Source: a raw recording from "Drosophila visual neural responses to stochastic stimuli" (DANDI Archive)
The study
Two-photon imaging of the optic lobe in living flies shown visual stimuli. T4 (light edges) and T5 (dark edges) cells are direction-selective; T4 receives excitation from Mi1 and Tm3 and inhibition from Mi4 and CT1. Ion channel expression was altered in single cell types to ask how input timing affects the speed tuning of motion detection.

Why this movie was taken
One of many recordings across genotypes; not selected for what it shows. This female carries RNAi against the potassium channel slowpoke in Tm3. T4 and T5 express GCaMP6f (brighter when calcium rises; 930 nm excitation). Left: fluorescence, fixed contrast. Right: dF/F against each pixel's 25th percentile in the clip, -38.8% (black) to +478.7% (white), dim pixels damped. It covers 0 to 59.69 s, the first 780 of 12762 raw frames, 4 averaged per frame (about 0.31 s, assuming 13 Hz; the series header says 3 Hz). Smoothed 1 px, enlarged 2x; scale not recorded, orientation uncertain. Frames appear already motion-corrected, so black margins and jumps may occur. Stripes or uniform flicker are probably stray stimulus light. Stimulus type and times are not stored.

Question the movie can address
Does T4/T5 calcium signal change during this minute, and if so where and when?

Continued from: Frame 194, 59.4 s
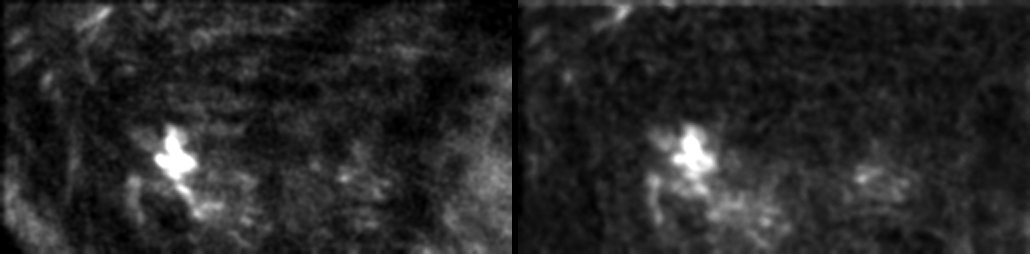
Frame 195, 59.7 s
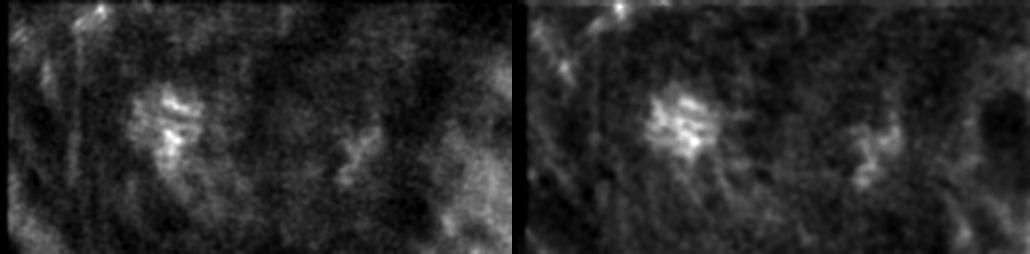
The T4/T5 wave moves further inward as the clip ends. In about 0.3 s the cross-shaped cluster gives way to a broader, dimmer rosette of terminal-like strands, with faint neurites trailing toward the lower edge where calcium is being cleared. The patch in the second strip also becomes compact and moves inward, keeping level with the first. Two separated groups advancing in step, at the speed of the earlier waves, fit one edge crossing a shared retinotopic map.

The brain does move at this moment: the field shifts sideways by less than 1% of its width, the border tissue gains a dark patch, and the rosette looks smeared. That movement blurs the picture but is far smaller than the wave's advance.

Over this minute T4/T5 calcium rose in five brief waves, at about 11, 23, 33, 45 and 59 s, against mostly quiet arbors. Three ran from the lower edge and two from the upper edge. The same order and timing in other flies, including a control, means the waves were probably driven by moving edges. Without stimulus records or matched controls, slowpoke's effect on timing remains untested.

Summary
From other work, T4 and T5 compare light signals from neighbouring points in visual space, and their axon terminals map that space across the lobula plate, one motion direction per layer [PMC5997761]. GCaMP6f reports calcium entering them when they depolarise.

Here most arbors sit near resting calcium, interrupted by five brief waves. Activity starts at the lower edge at 10.8 s and crosses to the upper edge by 12.6 s. A weaker wave takes the same path at 23.1–24.6 s. Two waves then run the other way, a strong one at 33.2–35.1 s and a weaker one at 45.2–46.8 s. At 58.8–59.7 s a strong wave starts again from the lower edge and closely repeats the pattern of 11 s. Each crossing takes about 2 s or less, at nearly the same speed, and each terminal brightens for only a few tenths of a second. This is what an edge crossing the eye should do, exciting neighbouring columns in turn. Between waves the cells return to rest. Brain movements also occur, most clearly at 16.9, 20.6, 28.3, 42.8, 47.1 and 56.3 s, but they do not produce an orderly advance.

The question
Yes. T4/T5 calcium rises locally and briefly, in narrow bands that sweep across the arbors at about 11, 23, 33, 45 and 59 s. Resting tissue stays in register to within about 1% of the field while the active zone crosses much of it. Three other flies, one with the same knockdown, one overexpressing slowpoke in Tm3 and one genetic control, respond at nearly the same times, and where travel can be followed it reverses on the same schedule. The waves are therefore probably locked to the stimulus, although small movements in depth may add to single frames.

Stray screen light, faint here and clear in other flies, rises around 11, 33 and 59 s and falls around 23 and 45 s. The strong waves therefore probably answer light edges through T4, and the weaker ones dark edges through T5. The T4 waves survive slowpoke knockdown in Tm3, but this clip cannot show whether their timing or speed tuning has changed.

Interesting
1. Opposite waves use neighbouring strips of terminals. Over the middle of the tissue, the waves at 33 and 45 s lie about a tenth of the field's width from those at 11, 23 and 59 s. These are probably adjacent lobula plate layers tuned to opposite directions. Moderate to high confidence in the displacement, moderate in the layers. Show edges in four directions while imaging a volume with a layer marker.

2. The probable light-edge waves are stronger than the dark-edge ones, even though Tm3, a T4 input, carries the knockdown. T4 may simply be driven harder by this screen, or be labelled more strongly. Moderate confidence in the difference here, low in the cause. Compare matched terminals for light and dark edges at several speeds in knockdown and control flies.

3. A group of neurites on one side, with adjacent border tissue, brightens at 32.0 and 56.3 s and faintly at 8.3 s, about 24 s apart and 1 to 2.5 s before each light-edge wave. Cells viewing the screen's margin may see the edge first, or the fly may move when it appears. Low confidence in either. Film the body, record stimulus times and add a calcium-insensitive red marker.

